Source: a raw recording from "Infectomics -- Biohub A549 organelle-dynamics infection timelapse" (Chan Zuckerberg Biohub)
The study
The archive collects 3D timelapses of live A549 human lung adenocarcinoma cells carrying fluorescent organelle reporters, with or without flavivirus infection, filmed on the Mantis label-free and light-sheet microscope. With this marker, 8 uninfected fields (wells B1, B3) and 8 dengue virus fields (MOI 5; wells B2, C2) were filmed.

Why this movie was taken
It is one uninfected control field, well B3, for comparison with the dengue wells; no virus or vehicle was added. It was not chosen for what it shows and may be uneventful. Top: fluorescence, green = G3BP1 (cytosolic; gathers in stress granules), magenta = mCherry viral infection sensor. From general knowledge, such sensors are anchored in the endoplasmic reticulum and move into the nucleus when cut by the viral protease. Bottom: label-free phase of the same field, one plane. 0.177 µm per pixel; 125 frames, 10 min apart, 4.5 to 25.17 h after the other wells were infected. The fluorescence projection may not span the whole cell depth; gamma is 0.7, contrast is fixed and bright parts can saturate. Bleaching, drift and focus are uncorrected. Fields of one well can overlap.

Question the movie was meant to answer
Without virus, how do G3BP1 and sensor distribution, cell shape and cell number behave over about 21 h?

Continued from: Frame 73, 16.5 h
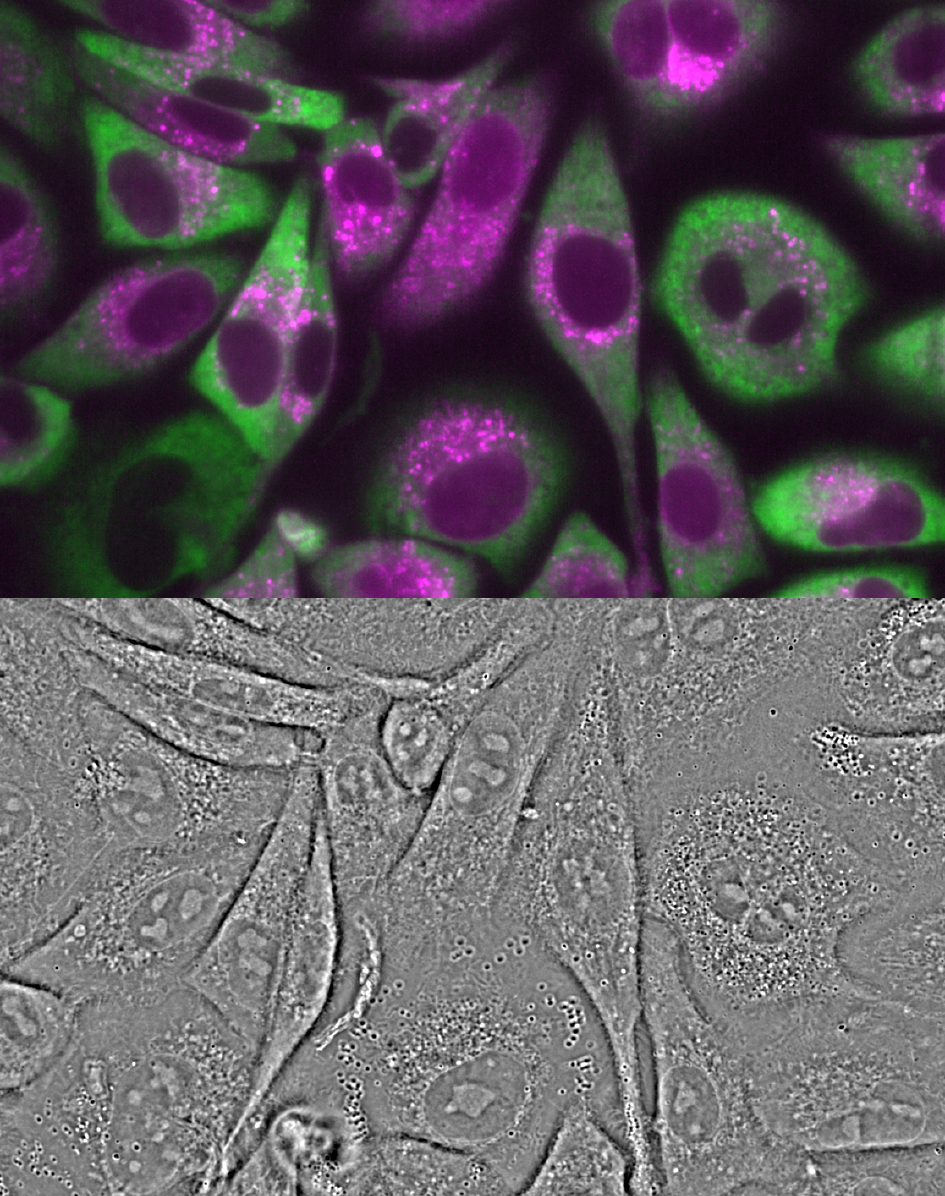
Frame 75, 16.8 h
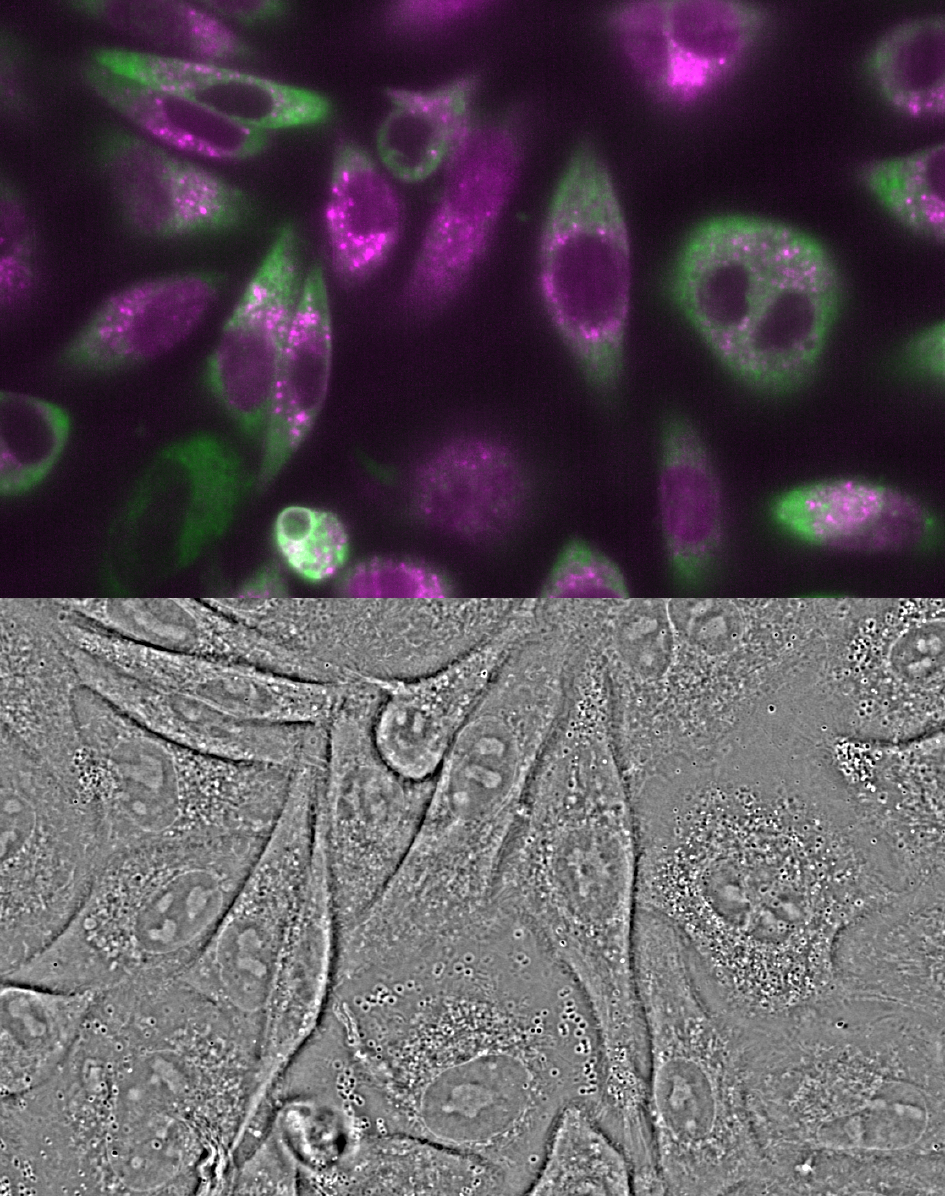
The living cells have not collapsed or lost their G3BP1. Between 16.7 and 16.8 h the light sheet probably shifted to a higher level, so thin margins and tails fade while phase still shows the same spread cells. The large, flat cell's nucleus blurs, yet its outline and nucleolus persist in phase, so this is not envelope breakdown. Thicker cells, such as the spindle pair and the small round-nucleus cell, remain sharper.

The corpse now stands out as a rounded body with G3BP1 surrounding a vacuole-like space and mCherry puncta inside. It therefore probably sits above the monolayer, supporting height or focus as the cause of its earlier fading. Some of its contents remain about 6 h after collapse, with no clear engulfment.

A thin, wrinkled fold containing faint G3BP1 shortens toward the large cell, probably a membrane ruffle being withdrawn, though debris is possible. No stress granules or new nuclear sensor accumulation can be inferred from this shifted view.

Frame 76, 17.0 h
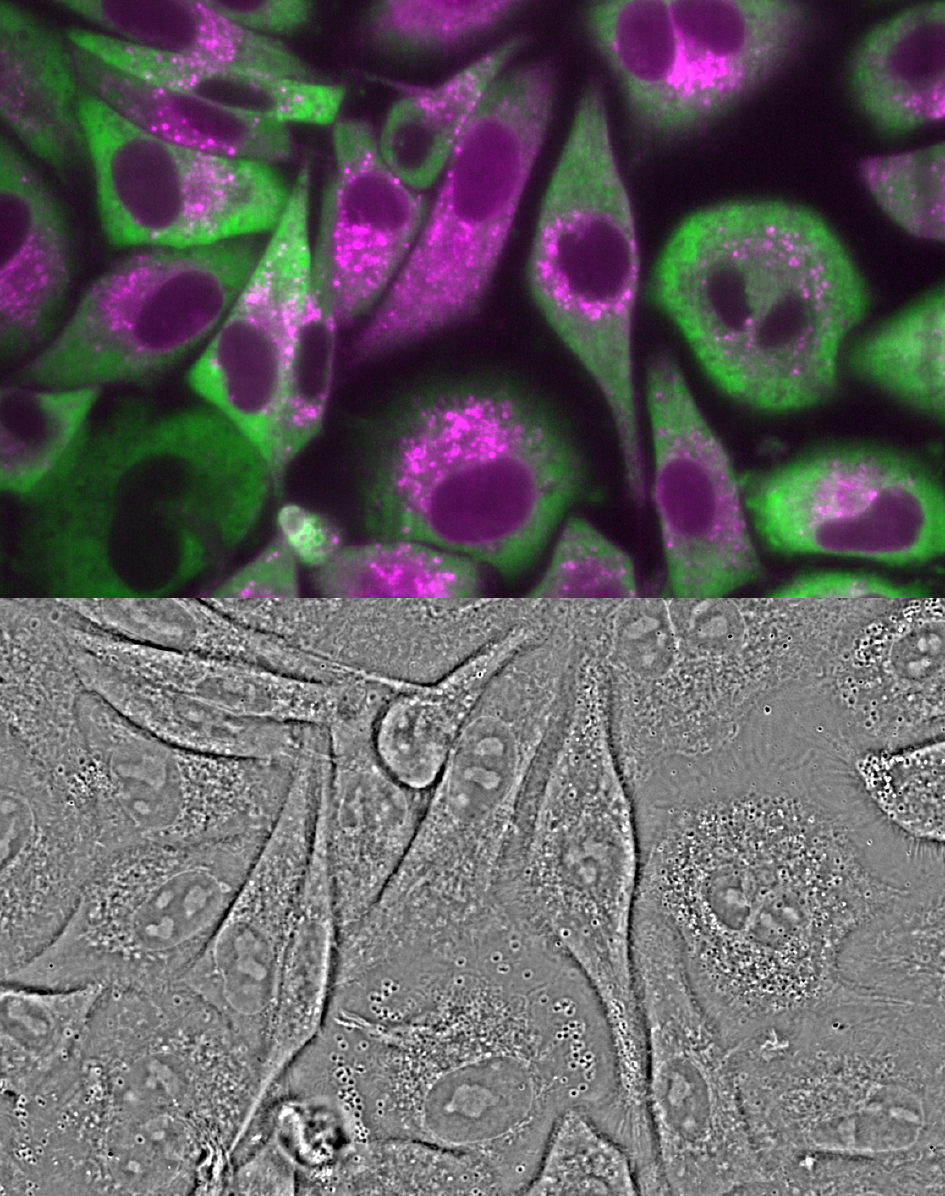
The living cells come through the apparent dimming intact. With the light sheet apparently back at monolayer level, G3BP1 again fills their margins and tails, and their nuclei are sharply bounded, including that of the large, flat cell, whose mCherry puncta cluster on one side. Recovery across the whole field within 10 min, with little change in phase, supports a shift in height rather than stress. G3BP1 remains smooth, without clear stress granules, and the even nuclear mCherry looks like the earlier background.

The corpse shows the opposite pattern: its G3BP1-rich body and vacuole-like space look smaller and dimmer while its phase outline hardly changes, as expected if the sheet now cuts lower through a body resting above its neighbours.

One real change is at the right edge, where a cell contracts to a smooth, domed outline, leaving fine, probable retraction fibres. Its markers now look mixed, without a clear nucleus in view, so it is probably entering mitosis, though the field edge hides much of it.

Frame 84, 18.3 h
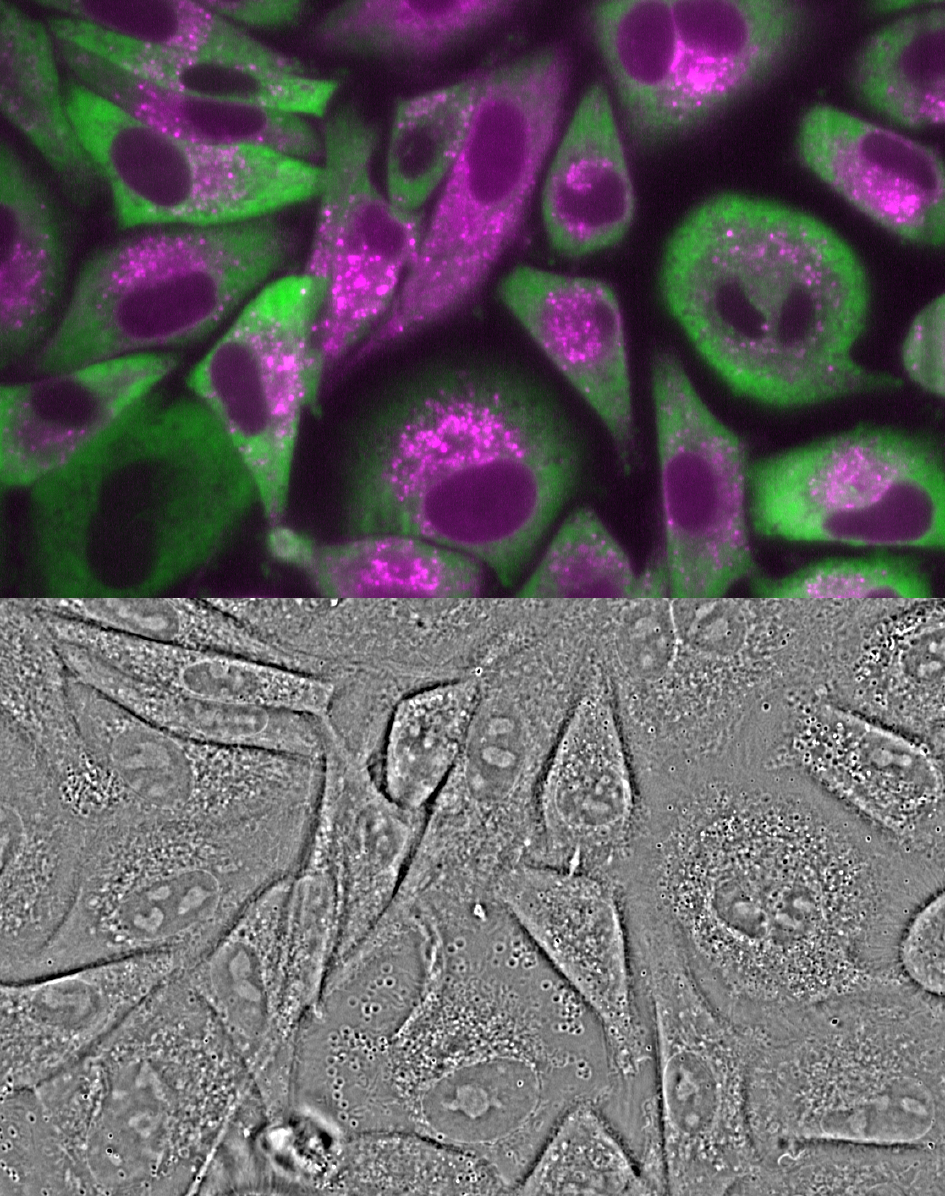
The tall central cell divides, moving from a sharply bounded nucleus at 17.0 h to two separated daughters by 17.7 h. At 17.2 h G3BP1 already fills most of its nuclear area and mCherry puncta have moved inward, yet its long tail persists, so envelope breakdown precedes full rounding. By 17.5 h it is a sphere with puncta in two polar groups, probably ensuring that each daughter inherits some; dark bars in the new daughters are probably condensed chromosomes. Both daughters respread from 17.8 h. By 18.3 h their nuclei again exclude G3BP1 and carry dim mCherry, and a thin link in phase may be the midbody.

The right-edge cell probably completes mitosis too. It is a rounded body on retraction fibres at 17.2 to 17.3 h, and by 17.5 h it holds a small G3BP1-free nucleus of roughly 30 square micrometres. That nucleus exceeds 100 by 18.3 h as the cell respreads into view, like a daughter's in early interphase; a sister would lie beyond the edge. Its G3BP1-rich neighbour retracts into a dome, cause unclear.

The slender partner's nucleus remains in phase but fades in fluorescence, probably through overlap with the blunting spindle cell. Stress granules remain absent.

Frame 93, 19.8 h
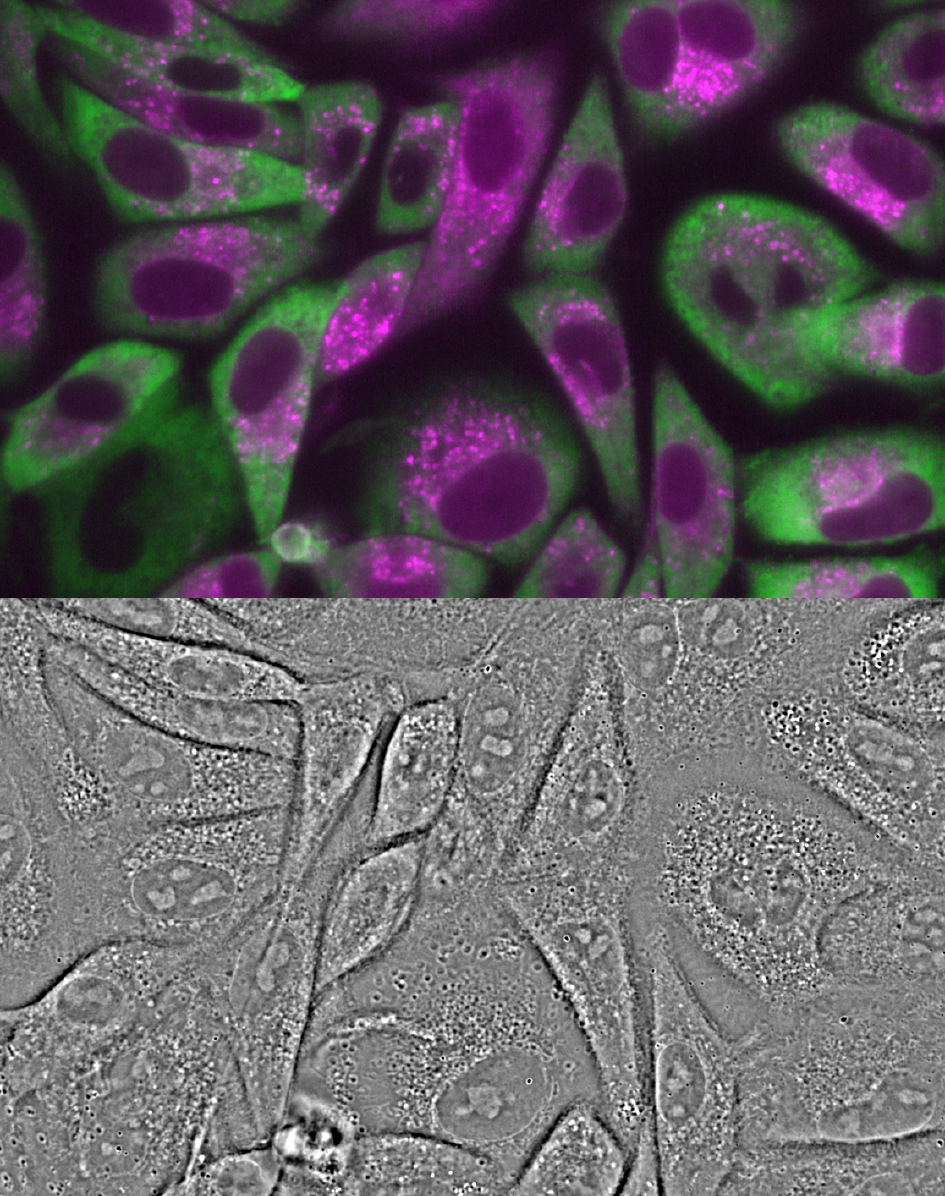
Another cell has probably passed through mitosis: the G3BP1-rich cell at the right edge, whose doming I could not explain at 18.3 h. It blebs at 18.5 h, then by 18.8 h flattens and sends a process onto the binucleate cell. By 19.8 h its nucleus clearly excludes G3BP1. The timing fits mitotic exit, but any sister lies outside the field.

The tall central cell's daughters elongate as their nuclei enlarge, and puncta that covered the lower nucleus move aside, as expected in early interphase.

The slender cell probably slides past the spindle cell toward the upper-left pair. Its puncta shift upward from 18.8 h and a G3BP1-free nucleus emerges there by 19.3 h, supporting overlap as the reason it had faded. The puncta-rich cell beside this path contracts sharply after 19.5 h and its nucleus becomes obscured; early mitosis or overlying puncta could explain this.

The corpse persists as a G3BP1-rimmed sphere. Living cells show no clear stress granules.

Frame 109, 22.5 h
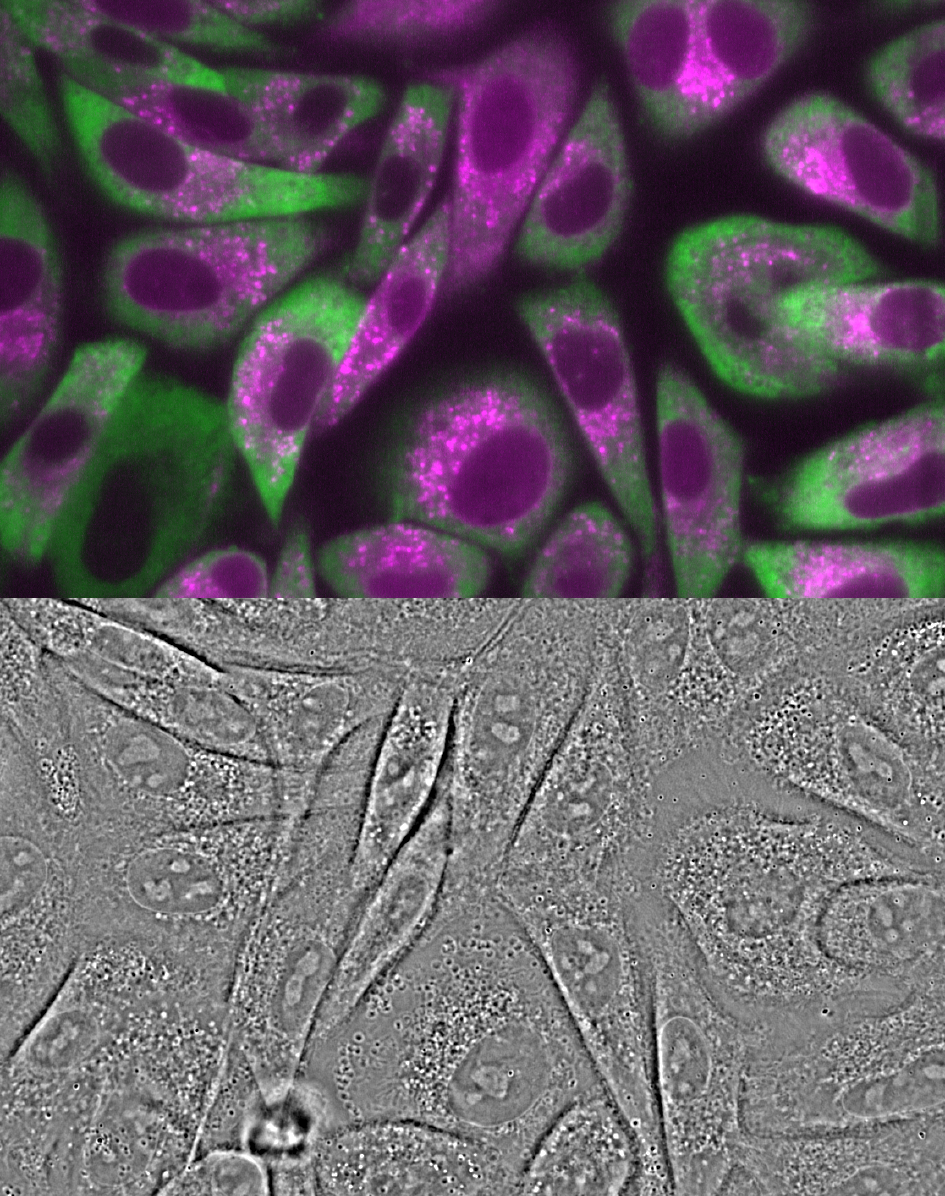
The cells spend this interval in interphase, migrating and rearranging without a visible division or stress granules. The puncta-rich cell beside the spindle cell was not entering mitosis: it lengthens without dividing, and by 22.0 h its clear, G3BP1-free nucleus emerges as puncta spread along its length, so overlying puncta probably hid it at 19.8 h.

The angular cell above it slides under the upper-left pair and flattens alongside them, while the adjacent small cell stretches into the vacated space. The binucleate cell draws back into a crescent around the intruding G3BP1-rich right-edge cell by 21.5 h, then spreads again so that the two overlap once more, and one of its nuclei is obscured at 22.5 h. That nucleus was still visible at 22.0 h, so overlap is likelier than its loss. In the lower central daughter, puncta gather in the cytoplasm beneath the nucleus, probably as organelles reorganise with elongation.

The corpse's markers fade from 20.3 h while its body persists in phase, increasingly defocused. It has probably risen out of the light sheet, though leakage remains possible.

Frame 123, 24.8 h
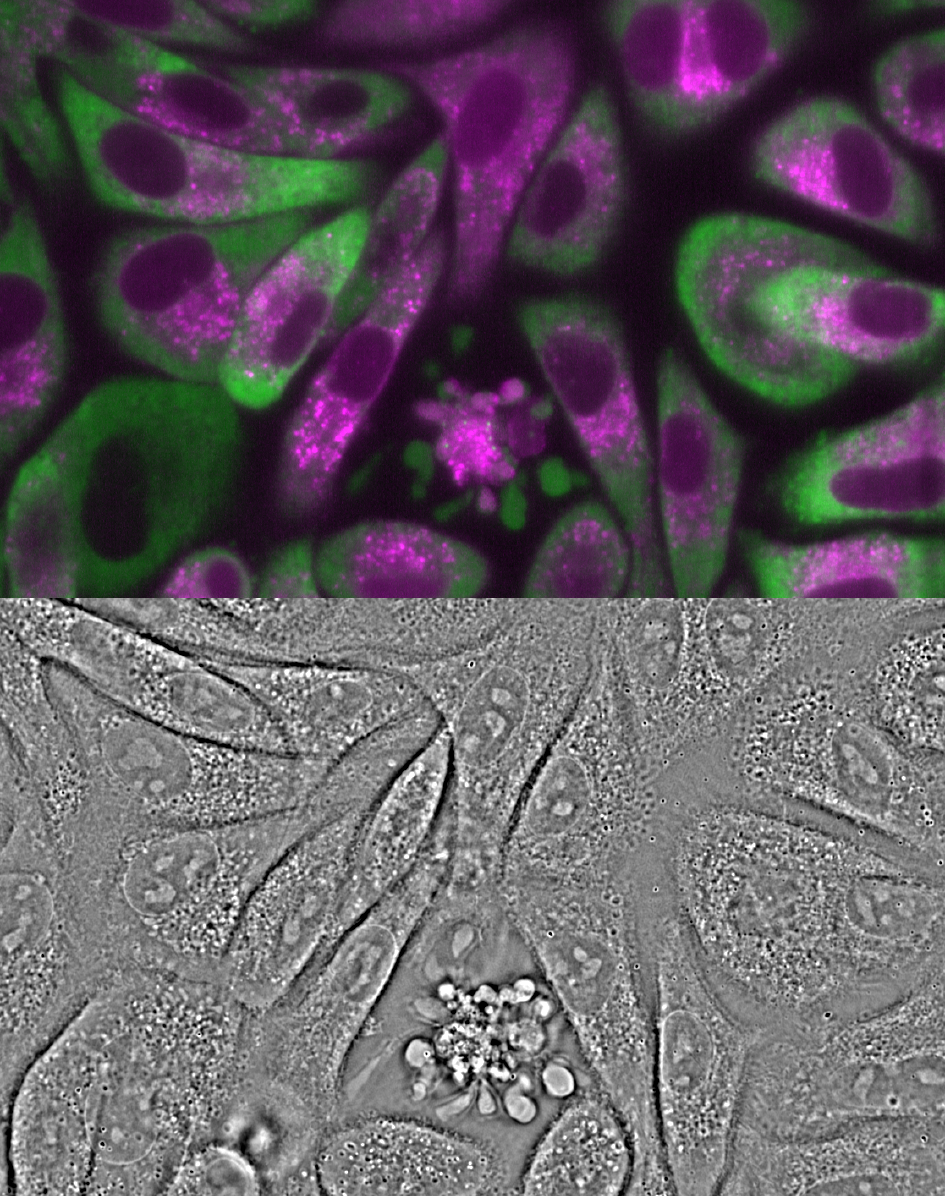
The large, flat cell has died, probably by apoptosis. It was still spread at 24.2 h, its nucleus sharply bounded and ringed by mCherry puncta; ten minutes later it had collapsed into a compact core, which still held an area of even mCherry, probably the nucleus, with separate bodies and fine strands left on the substrate, probably retraction fibres. By 24.5 h the core itself was fragmenting. Its contents sorted unequally: smooth, G3BP1-filled bodies look like organelle-poor cytosol, while puncta pack into the core. Smaller bodies with even mCherry and little G3BP1 may be nuclear fragments. Retained G3BP1 argues that many membranes were still intact at 24.8 h. No rounded metaphase or daughters were seen, and fragmentation is too extensive for mitotic blebbing. The trigger is unknown, but no stress granules or new nuclear sensor preceded it.

The puncta-rich cell beside the spindle cell slides further down along it, and the spindle cell's pointed tail retracts into a blunt, puncta-free end by 24.3 h. That falls in the same 10 min as the collapse, though a causal link is unproven. Neighbours keep diffuse G3BP1 and have not yet filled the vacated space.

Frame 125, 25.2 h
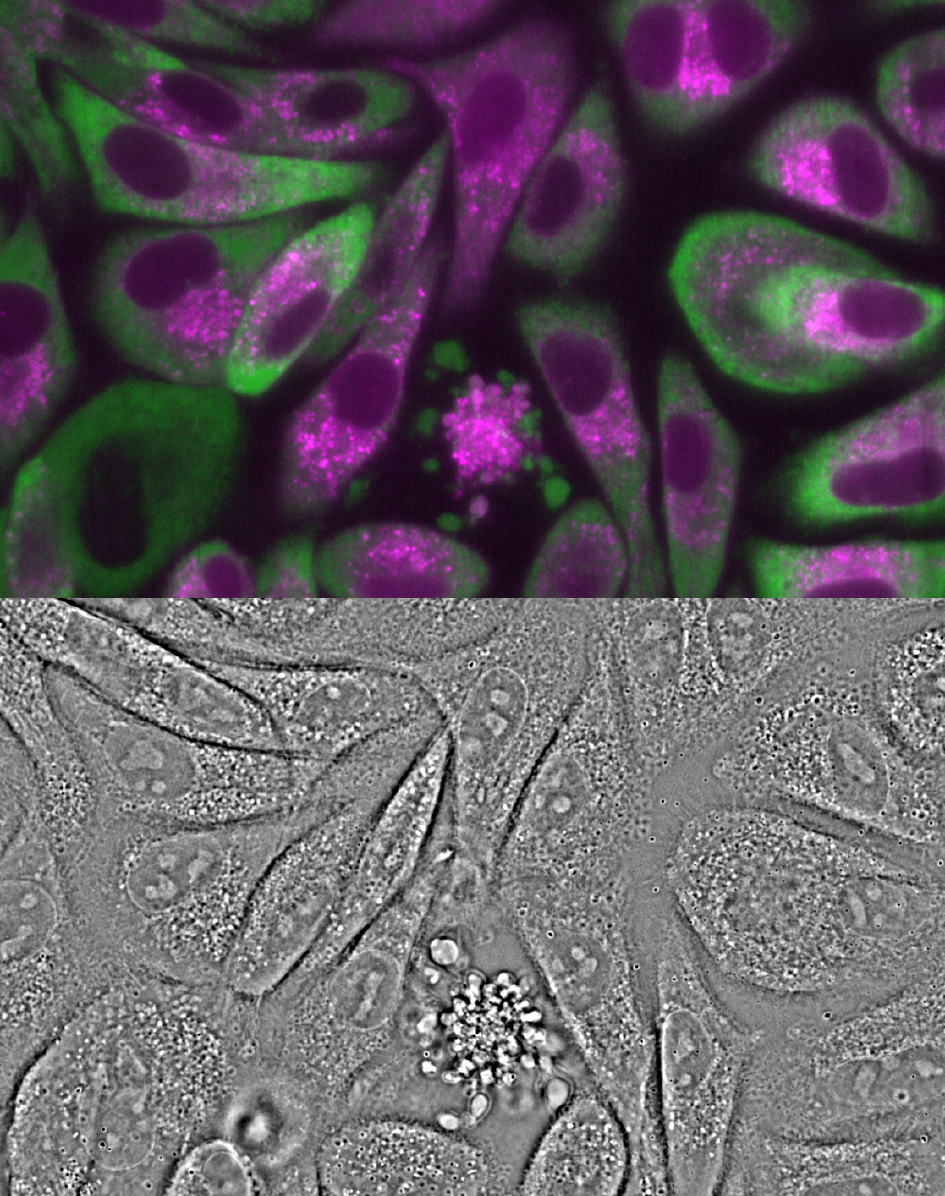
The dead cell continues its apoptotic disassembly. Its puncta-rich core tightens by 25.0 h, and by 25.2 h it is a rosette of small, fairly uniform, mCherry-filled blebs, refractile in phase. The larger body with even mCherry beside the core is no longer distinct, so the possible nuclear fragment has split, moved or been masked. The G3BP1-filled bodies stay separate and mostly get smaller, though one near the upper neighbour looks larger. Their retained G3BP1 argues against general membrane rupture; no uptake by neighbours is seen.

The puncta-rich cell beside the spindle cell begins to flatten toward the vacated space: its nucleus rounds, its puncta spread apart and its steep phase edge softens, probably because crowding has eased.

The film ends with uninfected cells that divided repeatedly and had two probable deaths without visible stress granules. Puncta and dim nuclear mCherry persist without virus, so dengue-driven nuclear entry must be judged against each cell's own baseline.

